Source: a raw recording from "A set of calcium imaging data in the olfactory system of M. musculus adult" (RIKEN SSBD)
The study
In vivo two-photon GCaMP imaging of sensory neurons, their axon terminals in olfactory bulb glomeruli, and mitral/tufted cells, comparing activity during nasal airflow and during odors at several dilutions.

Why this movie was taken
It is one trial of a concentration series (valeraldehyde, benzaldehyde, blanks) in one tracheotomized mouse, labelled valeraldehyde 1:2700 (odor and dilution inferred from the file label). GCaMP3 (brighter when calcium rises) is in mitral/tufted cells; that these are dendrites in glomeruli is inferred. Artificial sniffing, one cycle per 0.6 s (inferred). Both panels show the same 437 x 24 µm strip. Top: gray fluorescence, lightly smoothed. Bottom: dF/F against the mean of 48-53 s, blurred 4 µm: black no change, red +30%, yellow +80%, white +150% or more, blue -25%, cyan -50%. Detector offset is not subtracted; no motion or bleaching correction, so shifts or slow dimming can mimic change. 207 frames, 0.106 s apart, each the mean of 3 scans, cover 48.0-69.9 s of a 73 s recording. Stimulus times are not recorded; odor onset near 55 s is only inferred from sampled trials of the series. The recording was not chosen for its content and may be uneventful.

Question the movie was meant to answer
Does the calcium signal change around the presumed odor period or with the sniff cycle, and if so where along the strip, in which direction and for how long?

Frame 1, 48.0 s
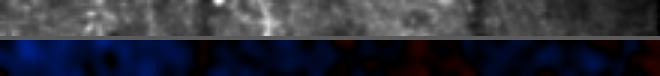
Mitral and tufted cells, the output neurons of the olfactory bulb, express GCaMP3 here, and the strip probably crosses their dendritic tufts in several glomeruli. Each glomerulus collects axons from sensory neurons that share one odorant receptor. Their glutamate excites the tufts directly and via other tufted cells, while periglomerular and short-axon cells restrain them, so calcium can rise or fall. Nasal airflow alone can also drive sensory neurons, in part mechanically, so artificial sniffing may impose a 0.6 s rhythm before any odor. The trial asks what dilute valeraldehyde adds to that rhythm, and in which glomeruli.

The labelled neuropil is mottled and crossed by a bright thread, probably a thick dendrite. Dark gaps may be glomerular borders or vessels, and a dark-centred ring may be an unlabelled cell body or a small vessel. One end of the strip is dim, with little labelled dendrite or poor focus.

The tufts are near rest, before the presumed odor. GCaMP3 sits slightly below its baseline mean over the long stretch farthest from the dim end, and marginally above it in a few patches elsewhere. That dip could be a trough between sniff-driven inputs, but one frame cannot separate this from noise or slow drift.

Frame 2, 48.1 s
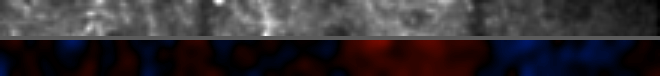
Calcium may be rising together in one group of tufts. GCaMP3 climbs slightly above baseline throughout the stretch that holds the dark-centred ring, where only a few patches were raised 0.1 s ago. The rise stops near the dark gap on the dim side, and the neuropil just beyond it stays slightly below baseline. That edge suggests the gap is a glomerular border and the stretch mostly one glomerulus, whose tufts share sensory input and excite one another. Tissue shift would more likely leave paired bright and dark edges than a broad, even rise.

The tufts farthest from the dim end return from their dip to a mixture around baseline, so that dip was brief and not slow drift. Both changes are small, well below +30%, and before the presumed odor. Airflow-driven input is a plausible cause, but only a repeat about 0.6 s later would tie them to the sniff rather than to spontaneous activity or noise.

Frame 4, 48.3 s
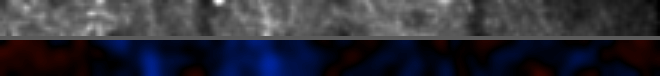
The small rise in the tufts around the dark-centred ring was brief. GCaMP3 there stays about 6% above baseline for 0.2 s, then slips just below it within one frame. If it was calcium, a short burst of shared input probably ended and calcium was cleared. The speed does not rule that out: GCaMP3 fell with a decay time of about 0.2 s in beating heart cells (PMC4630588), and baseline here is the average of ongoing activity, so the signal can drop below it whenever input pauses.

The neighbouring stretch with the bright thread slips below baseline over the same interval, most strongly along the thread itself, which dims without moving sideways. Less input or local inhibition could lower calcium there, but a slight focus shift would also dim a thin dendrite, and movement in depth could produce broad changes like these.

The tufts farthest from the dim end become faintly raised, so the stretches do not change together. All changes remain below 30%, and less than one presumed sniff cycle has passed, so no rhythm can be claimed.

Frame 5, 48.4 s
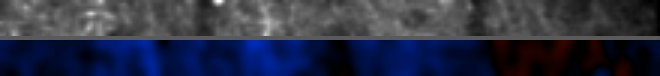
Calcium now appears lower than baseline in nearly all the tufts at once, from the end farthest from the dim side up to the dark gap beyond the ring. The far tufts go from faintly raised, at their outer end, to 5-9% below baseline within 0.1 s, and the tufts around the ring deepen their slight dip, while the thread's stretch was already low. The dips average only 5-10%.

A shared pause in airflow-driven input could lower several glomeruli together, and falls this small are not too fast for GCaMP3 when the baseline already includes ongoing activity. The strip as a whole moves sideways by less than 0.2 µm, so lateral movement cannot explain a dip this broad, though a small depth shift from pulse or breathing could. Neuropil beyond the gap turns slightly positive instead. That could be a tilt of the tissue, or another glomerulus that peaks at a different point of the sniff, since mitral and tufted cells are known to prefer different sniff phases (PMC7378796). One dip cannot decide between these.

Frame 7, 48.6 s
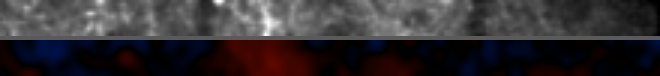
Calcium probably rises in the tufts around the bright thread, the clearest candidate so far for airflow-driven input before the presumed odor. GCaMP3 there climbs in two steps over 0.2 s, from about 10% below baseline to about baseline and then 7% above it. The thread and surrounding neuropil brighten together without moving sideways. The rise spans roughly 70 µm, a plausible glomerular width, and ends near the dark gap on the side away from the dim end, as expected if tufts sharing one sensory input were excited together.

The far tufts stay low for another 0.1 s, then return to a mixture around baseline. The ring's tufts recover too, with a faint rise on the side facing the thread. This staggered recovery argues against one uniform depth shift, but the slight positive signal beyond the other gap fades as the dips lift, so a tilt reversing remains possible. A repeat near 49.2 s would support sniff coupling.

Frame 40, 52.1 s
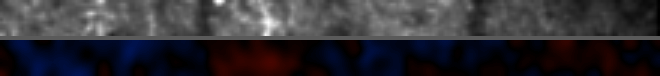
Calcium in the tufts rises and falls once per presumed sniff, with no lasting change over these 3.5 s. GCaMP3 around the ring peaks every 0.6 s throughout, and the thread's tufts and inner far tufts keep the same beat. One full cycle runs from a trough at 51.5 s to a peak at 51.7 s and back to a trough at 52.0 s, strongest around the bright thread, which is rising again at 52.1 s. The average swing is about 6-8% either way. The outermost far tufts follow the beat only weakly and irregularly.

Airflow-driven input is the likely cause. In tracheotomized rats, airflow without odor imposes its rhythm on bulb activity (PMC3027679). A tracheotomy also lets nasal airflow be set apart from the animal's breathing, so breathing movement need not share this beat. Sideways movement at this rhythm is at most about 0.2 µm, too little to brighten whole tufts. Neuropil beyond the gap near the ring peaks about half a cycle later; a tilt in depth could do this, but so could a glomerulus with another preferred sniff phase. An odor response must outlast or exceed this swing.

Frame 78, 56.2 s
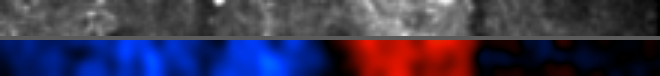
The tufts around the dark-centred ring are now strongly excited, probably by valeraldehyde activating their shared receptor input. The airflow swing continues unchanged there until 55.0 s. GCaMP3 then jumps to about +30% at 55.3 s, falls back to +14%, and climbs again to about +50% (brightest parts above +60%) at 55.9 s before dropping to about +23% by 56.2 s. These two pulses, 0.6 s apart, keep the beat of the earlier swing, so odor input probably arrives sniff by sniff on a raised level. The response fills roughly 90 µm with sharp limits on both sides, strengthening the view that this is one glomerulus.

Within the same sniff or so, the far tufts fall below their usual troughs, at about 55.0-55.1 s, and the thread's tufts follow by about 55.5 s. All then stay about 11-20% low, lowest along the thread and the thin dendrite of the inner far tufts, and the inner far tufts lose most of their swing. Inhibition from periglomerular or short-axon cells, or reduced sensory input, could lower their tonic calcium. Structures stay in place and neuropil beyond the gap remains near baseline, so tissue movement alone is unlikely.

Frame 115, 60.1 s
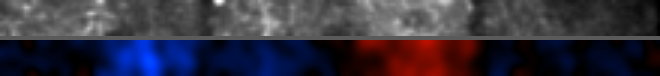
The excitation around the dark-centred ring comes as one calcium pulse per sniff and shrinks with each. Seven pulses, about 0.6 s apart, peak at roughly +50, 41, 29, 24, 18, 14 and 13%, while the troughs sink from +22% to just below baseline. A decline this gradual, with the pulses still arriving, suggests adapting sensory neurons or periglomerular feedback onto their terminals rather than odor offset. In other work, habituation over 30 s of odor reflected reduced peripheral input (PMC4585128).

Suppression outlasts the strong excitation, but unevenly. The outermost far tufts are released by about 56.8 s and then stay near baseline. The inner far tufts stay 15-20% low almost throughout, and their sniff swing is nearly abolished. The thread's tufts recover slowly to about 10% low, with a reduced swing. The sharp limit between outer and inner far tufts suggests separate glomeruli. Losing the swing along with the tonic level fits removal of airflow-driven excitation; mitral and tufted cell suppression was usually accompanied by reduced glutamate in other work (PMC8059884). Silencing one glomerulus's swing while its neighbour pulses is not what tissue movement or bleaching would do.

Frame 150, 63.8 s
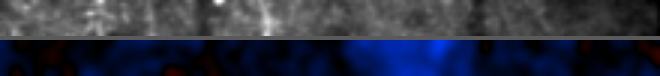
The odor drive probably ends near 61 s, and the glomeruli switch state within about one sniff. The tufts around the dark-centred ring give a last small pulse at 60.8 s, then fall to about 17% below baseline by 61.6 s. The next pulse, due near 61.4 s, never comes, and GCaMP3 there stays low and almost flat until about 63 s, when a small ripple returns. The drop has the same sharp limits as the earlier excitation, so it is probably an after-effect in that glomerulus. Adapted sensory neurons may give less airflow-driven input, or periglomerular inhibition or the cells' own afterhyperpolarization may outlast the odor.

The suppressed neighbours are released. The thread's tufts jump from about -14% to +7% between 61.1 and 61.4 s and resume their full swing. The inner far tufts follow more slowly, swinging again from about 61.9 s and reaching +12% at 62.6 s. The outermost far tufts rise to 10-14% above baseline at 61.4-62.3 s and are back by about 63.3 s, perhaps a rebound. All these changes are reversible, so not bleaching. The swing vanishes around the ring while the thread's is full size, so tissue movement cannot be its main cause.

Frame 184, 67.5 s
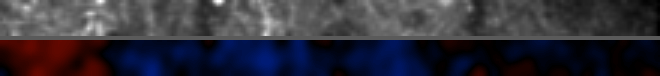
The after-effect in the glomerulus around the dark-centred ring is wearing off. Its tufts regain a regular 0.6 s swing, growing from about 4% to 5% either way, as their cycle average climbs from about 15% below baseline to 8% below. They still dip about 14% at 67.0 s, but GCaMP3 peaks within about 3% of baseline at 67.3 s, especially on the side near the dark gap. The sniff-linked swing and the tonic level return together, which fits sensory neurons recovering from adaptation, though fading inhibition could do the same. The thread's tufts meanwhile swing at full size around baseline, so the ring's small swing is its own.

The outermost far tufts behave separately, climbing from slightly below baseline at 66.8 s to about +8% on average at 67.5 s. Meanwhile the inner far tufts fall from a similar rise to about 5% below baseline. The sharp limit between them is the one seen at 60.1 s, which supports two glomeruli with independent input. The outermost tufts keep no clear sniff beat, so their change looks more like spontaneous or slower fluctuation. It is too late and too small to call an odor response.

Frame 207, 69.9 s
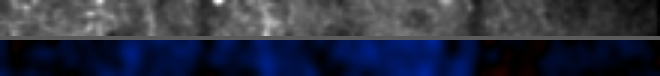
The glomerulus around the dark-centred ring has not fully regained its resting calcium. Its tufts swing once per sniff, but GCaMP3 reaches only about 1-4% below baseline at the top of each swing and 9-13% below at the bottom, so the cycle average stays some 6-8% low. Weaker tonic input or lingering inhibition could hold it down. Slow bleaching or focus drift could add to so small a deficit, although neuropil beyond the gap shows no such loss.

The thread's tufts, suppressed during the odor, have their full swing back and now cycle close around baseline, dipping at 69.4-69.6 s, rising at 69.7-69.8 s and dipping again. Neuropil beyond the gap brightens during the first dip, keeping its half-cycle offset, as it did before the odor.

The outermost far tufts peak at about +11% at 67.6 s, lose that late rise by 67.9 s and dip to about -10% at 69.6 s, returning towards baseline more slowly than the thread's tufts. That timing hints at separate input, but not a second odor response. The clearest odor-period signals remain the ring's pulsed excitation and its neighbours' reversible suppression.

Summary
Mitral and tufted cells receive sensory input in glomeruli, where local interneurons can suppress them. Before the presumed odor, GCaMP3 in the ring's, thread's and inner far tufts swung by 6-8% either way every 0.6 s. From about 55.2 s the glomerulus around the dark-centred ring gave one calcium pulse per sniff, ten in all, growing to about +50% at 55.9-56.5 s and shrinking to +11% by 60.8 s. Near 61 s the pulses stopped, and it fell to about 17% below baseline with almost no swing until 63 s; a deficit of 6-8% remained at the end. Its neighbours fell as it rose. The outermost far tufts were low at about 55.0-56.7 s and rose 10-14% after 61.3 s, the thread's tufts were low until about 61.2 s, and the inner far tufts until about 62 s. Valeraldehyde probably excited one glomerulus while inhibition, or loss of airflow-driven input, lowered calcium in the others.

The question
Yes, for both. Around the presumed odor period, calcium rose in the ring's glomerulus, roughly 90 µm wide, for about 6 s and then stayed below baseline for the rest of the movie. It fell 15-20% in the thread's and inner far tufts for 6-7 s, and briefly in the outermost ones. The sniff-period swing is mostly neural: it disappeared from the inner far tufts during suppression and from the ring's tufts after the odor, while other glomeruli kept it, and sideways movement at that rhythm was at most about 0.2 µm. Neuropil beyond the gap peaks half a cycle later, which may be another sniff phase or some depth movement. A blank trial showed the same swing and no excitation of the ring. It was not silent, however: the outermost tufts rose about 15% and the inner far tufts dipped about 7% over the same seconds, so a flow change or residual odor may contribute. Odor times remain inferred.

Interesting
1. Suppressed tufts lost their sniff swing as well as their tonic calcium. This fits withdrawn excitation; elsewhere, mitral and tufted cell suppression usually accompanied reduced glutamate (PMC8059884). Sure of the lost swing, unsure of the mechanism, since GCaMP3 may also respond less at low calcium. Image glutamate and calcium together, and block GABA receptors locally.

2. The ring's glomerulus fell silent below baseline after its excitation and regained tonic level and swing together. It also dipped after benzaldehyde in other trials. Sensory adaptation, lasting inhibition or afterhyperpolarization could cause this. Fairly sure of the event. Image sensory terminals alongside.

3. Neighbouring glomeruli were released at different times: the outermost far tufts about 5 s before the inner ones, across a sharp limit, and the thread's tufts in one sniff near 61 s. Suppression may be glomerulus-specific rather than graded by distance. Fairly sure of the borders, which recur across trials; one trial per condition. Repeat across odors and dilutions with recorded valve times.

